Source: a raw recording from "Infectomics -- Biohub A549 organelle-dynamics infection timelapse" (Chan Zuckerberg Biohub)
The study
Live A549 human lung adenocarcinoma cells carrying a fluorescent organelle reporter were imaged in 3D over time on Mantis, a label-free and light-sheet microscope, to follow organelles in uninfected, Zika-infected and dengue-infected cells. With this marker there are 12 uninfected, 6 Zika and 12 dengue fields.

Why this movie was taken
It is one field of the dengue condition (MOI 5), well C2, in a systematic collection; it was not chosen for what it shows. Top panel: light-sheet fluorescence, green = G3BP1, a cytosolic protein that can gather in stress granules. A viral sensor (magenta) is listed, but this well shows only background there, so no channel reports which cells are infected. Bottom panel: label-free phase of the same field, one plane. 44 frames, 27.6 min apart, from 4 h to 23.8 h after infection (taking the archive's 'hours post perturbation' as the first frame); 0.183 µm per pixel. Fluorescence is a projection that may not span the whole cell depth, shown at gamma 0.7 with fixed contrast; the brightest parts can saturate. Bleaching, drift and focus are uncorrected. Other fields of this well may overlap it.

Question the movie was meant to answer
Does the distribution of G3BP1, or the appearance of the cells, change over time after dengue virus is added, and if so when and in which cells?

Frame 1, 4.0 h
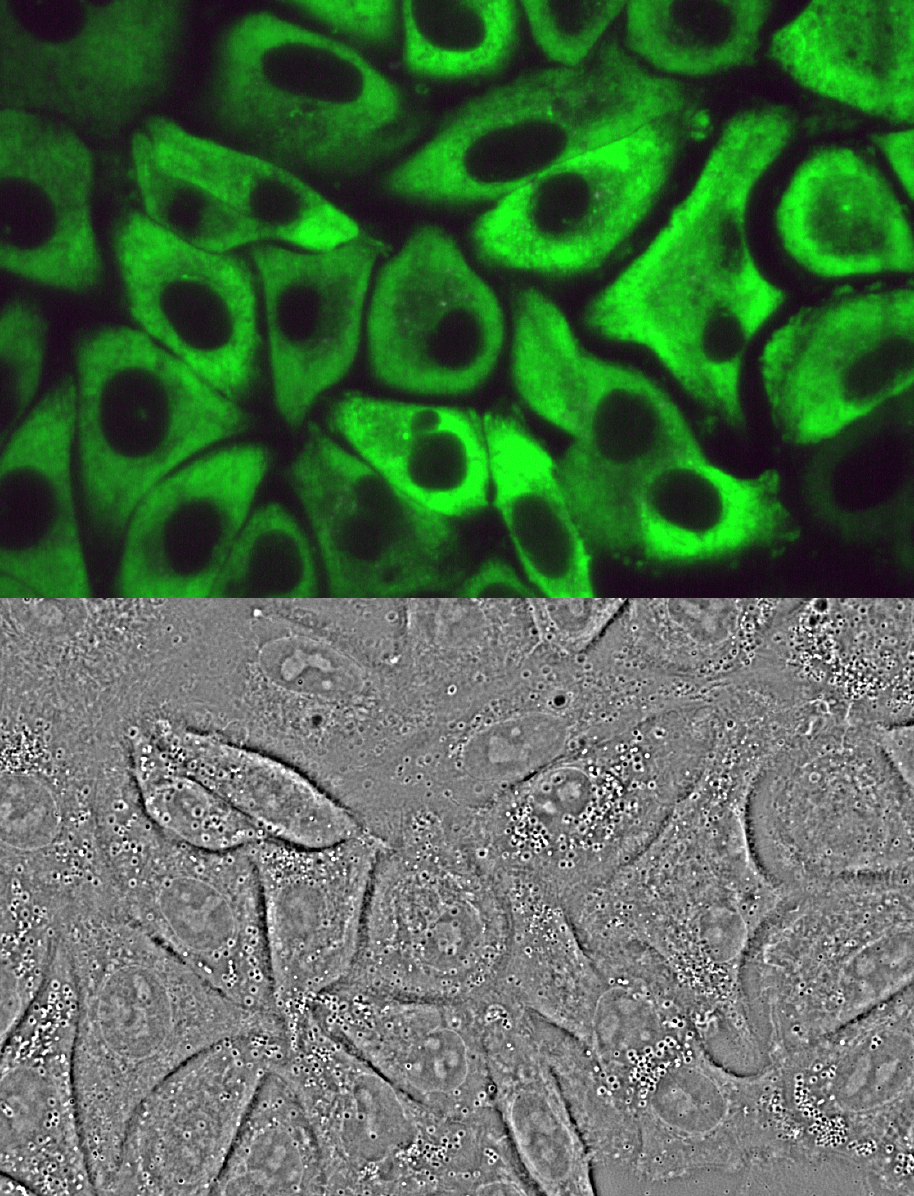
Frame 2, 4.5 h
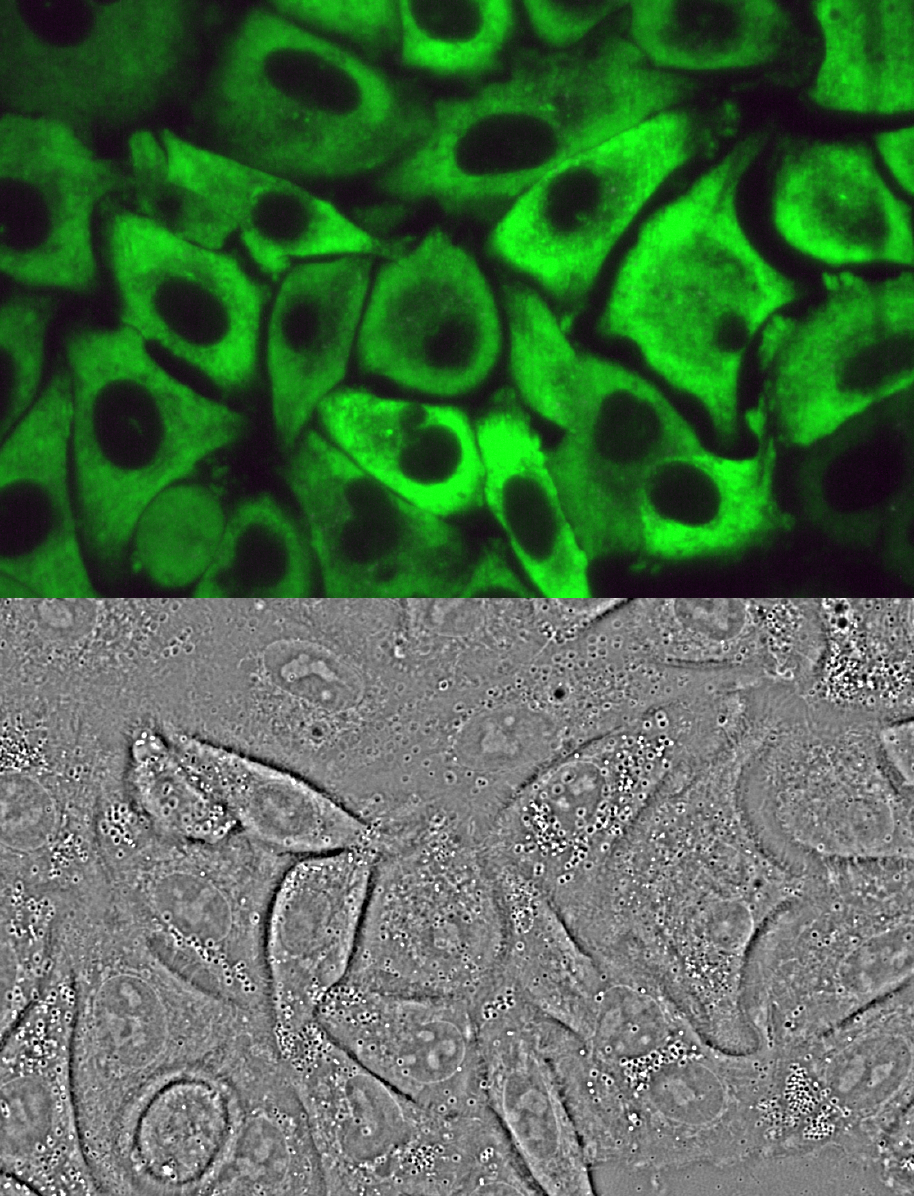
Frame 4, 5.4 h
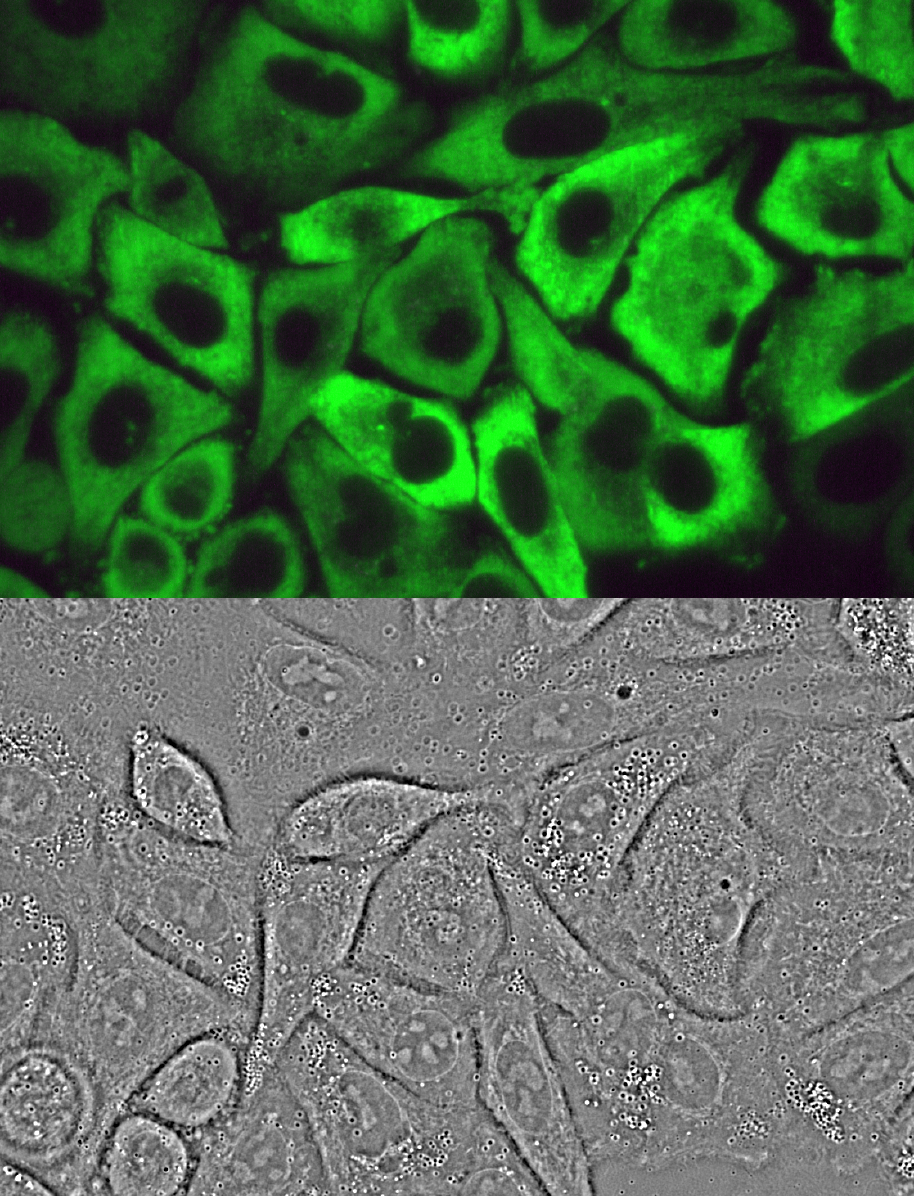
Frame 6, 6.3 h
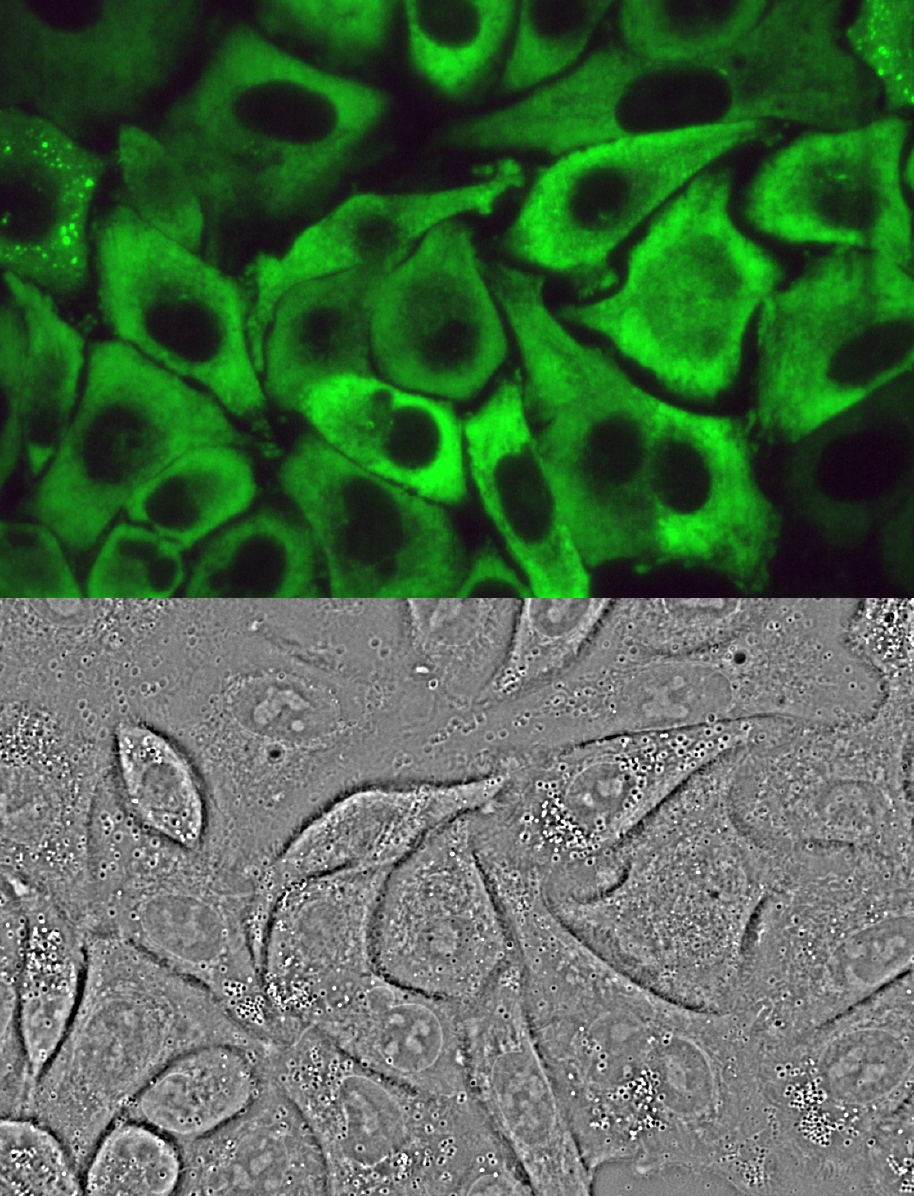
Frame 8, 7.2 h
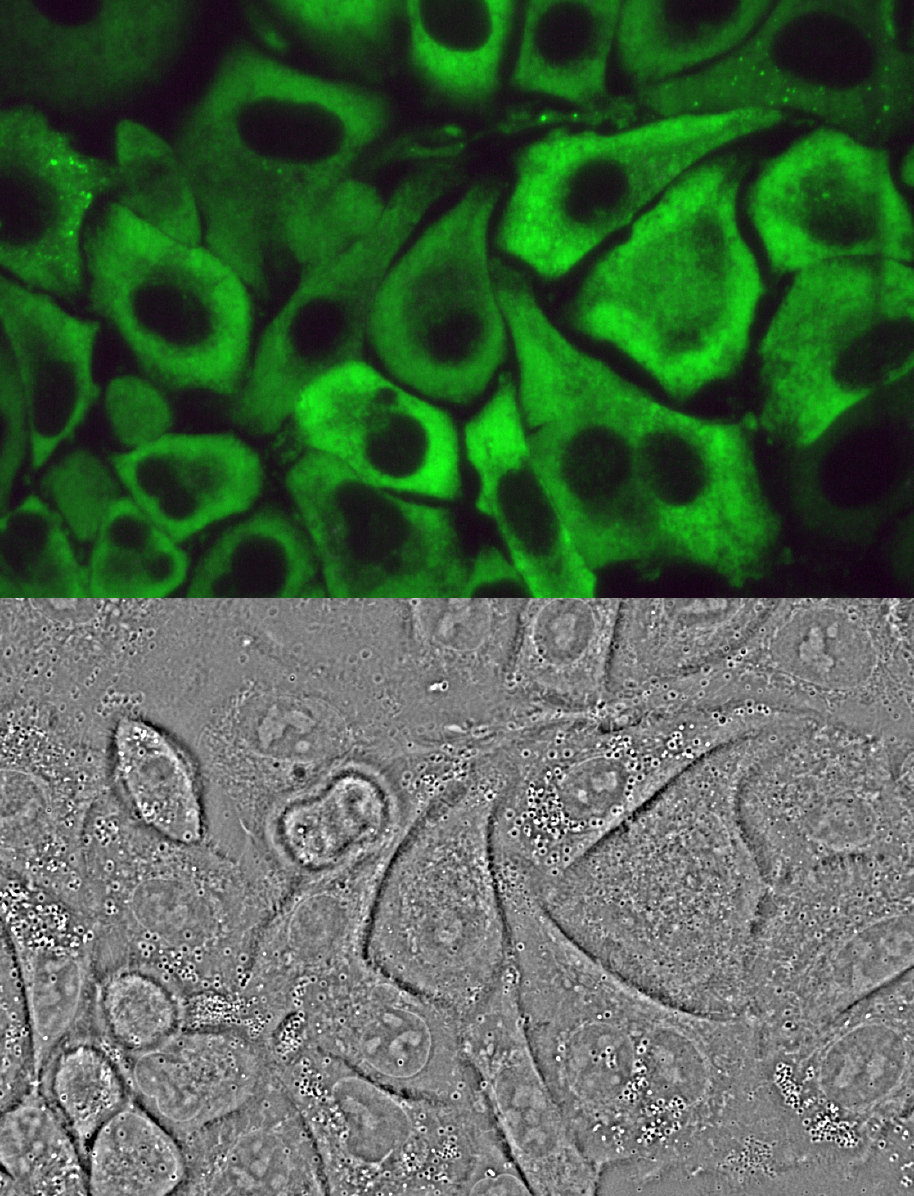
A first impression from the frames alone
Late, recurrent G3BP1 condensation in a dengue condition where suppression is often reported. Frames show diffuse G3BP1 in nearly all cells early and foci in many cells late, with recurrence in several. The earlier count rose about fourfold here and about threefold in two other dengue fields, but not in two uninfected fields from one well. Prior work in liver cells describes mostly suppressed granules in dengue infection. Inference: A549 cells may permit cycling granules, or the granular cells are uninfected bystanders exposed to interferon or other signals.

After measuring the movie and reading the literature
Protein clumps appear late in virus-exposed cells
In all 4 fields of human lung cells given dengue or Zika virus, but in neither of 2 uninfected fields, the stress-granule protein G3BP1 gathered into more bright dots over a day; in 2 of 4 cells traced, the dots came, went and came back.

What could not be tested comes first. No channel shows infection in this well, only one uninfected well could be opened, no sensor-bearing uninfected well exists among the listed movies, and there is one granule marker. Cause and mechanism are therefore inferred.

The observation itself holds. G3BP1 is diffuse in most cells early, with a small granular bump near 6 h, and many cells hold bright round foci at the end. Foci density rises in 3 of 3 dengue fields (two wells) and, less, in 1 of 1 Zika field; it does not rise in 2 of 2 uninfected fields from one well. The change is thus not peculiar to dengue. Planted spots are recovered about equally in all six movies, so the flat controls are not detector blindness.

Could the projection have produced it? It may miss part of the cell depth, and the main movie shifts plane in frames 19-21 and 26. The late foci are plain outside those frames, but depth was not strictly matched and the weak depth proxy drifts upward in the main field. The gap between episodes is more exposed to this, since foci could leave the sampled slab. In the C2_000001 cell, nucleus and outline look alike across the gap; in cell A the plane looks the same by eye only.

Four cells were traced, chosen by eye. Two switched on, lost nearly all foci, switched on again and broke up within about 1-3 h of the second onset. Two had one long episode and did not break up. Recurrence is seen in 2 of 4; its frequency is unknown, and 'several' was not verified.

The reader offered permissive A549 cells or bystanders. In C4, 6 of 16 hand-placed cells were granular at frame 32, all with nuclear sensor, and in one cell nuclear sensor preceded foci. That leans towards infected cells. Against it, 9 of 15 cells with nuclear sensor had few or no foci, granular cells had lower sensor ratios than these nine, and only one cell had low nuclear sensor. The bystander reading is weakened, not excluded.

I favour dynamic stress granules in infected cells at about even odds. RNase L-dependent bodies, bystanders and a well effect remain. The nearest paper opened, PMC5225315, reports suppression but notes earlier 'few sporadically oscillating SGs' with dengue in Huh7. What may be new is the A549 setting and the clear late rise. Staining viral protein, dsRNA and eIF3 at the end, and counting B1 and B4 by well, would decide.

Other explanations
1. Uninfected bystanders responding to interferon or other signals: about 15% as the main cause. For: only a subset is granular; paracrine granules are reported for another virus (PMC8976915, abstract). Against: 6 of 6 granular C4 cells at frame 32 had nuclear sensor. Weak, because 15 of 16 cells had it. Untestable in C2.
2. RNase L-dependent bodies rather than stress granules: about 15%. For: these are a separate class of granule (PMC13426940, abstract) and some cells show many small dots. Against: coarsening, fading and return, which I infer fit stress granules better. One marker cannot decide.
3. Well, crowding or imaging effect: about 15%. For: one uninfected well, whose fields look sparser. Against: the same imaging gave no rise in B1 while three infected wells rose.
4. Depth, projection or detection artefact: under 5% for the rise. For: depth shifts at frames 19-21 and 26 and an upward drift of the weak depth proxy in the main field. Against: similar planted-spot recovery and foci obvious by eye.
5. Condensation before death, as a contributor: about 20%, overlapping the others. For: 2 of 2 recurrent cells broke up about 1-3 h after the second onset. Against: cells D and E kept foci for over 5 h without breaking up.

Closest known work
PMC5225315 (opened, keyword passages) is the nearest. Same: dengue and granules; it says the group earlier found that dengue in Huh7 'induced few sporadically oscillating SGs', and shows translational repression by dengue in A549. Different: it reports suppressed granules, none detectable in dengue-infected Huh7 with eIF3B. Left as possibly new: A549, G3BP1, a clear late rise in foci, and single-cell recurrence in 2 cells.
PMC6613768 (opened, keyword passages): Zika in Huh7, MOI 5, 24 h; 1-25% of untreated infected cells had granules depending on the marker. Fixed cells, another line.
PMC3873964 (tried, not in the open collection): stress granule oscillation in virus infection, known here only from its citation.
PMC8976915 (abstract only): paracrine granules in bystanders, another virus.
PMC13426940 (abstract only): RNase L-dependent bodies against stress granules, adenovirus.
PMC8177694 (abstract only): RNase L and dengue mRNA; whether it images G3BP1 foci in dengue-infected A549 was not checked and could remove the remaining novelty.

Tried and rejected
Thresholds 0.10-0.20: mostly texture; 0.3, 0.4 and 0.6 are all printed in a check. Two automatic C4 nuclear segmentations failed, with few or wrong nuclei; their tables are not used. A check replaced them with nuclei placed by hand after viewing the images, so it is descriptive and carries no test. The area of compact sensor signal rose little (20% -> 23%, peak 29%) while its 98th percentile rose 0.31 -> 0.82. The p99/median ratio in the C2_000001 box fell 4.10 -> 1.96 and returned to 3.54, but was already 2.5-2.9 before onset because the box holds other structures, so it is not used. Strict depth matching was not achieved. A folder other3 was present in /data without my opening it; my loops in checks read it. Its identity is guessed from its name, and it is not counted as evidence.

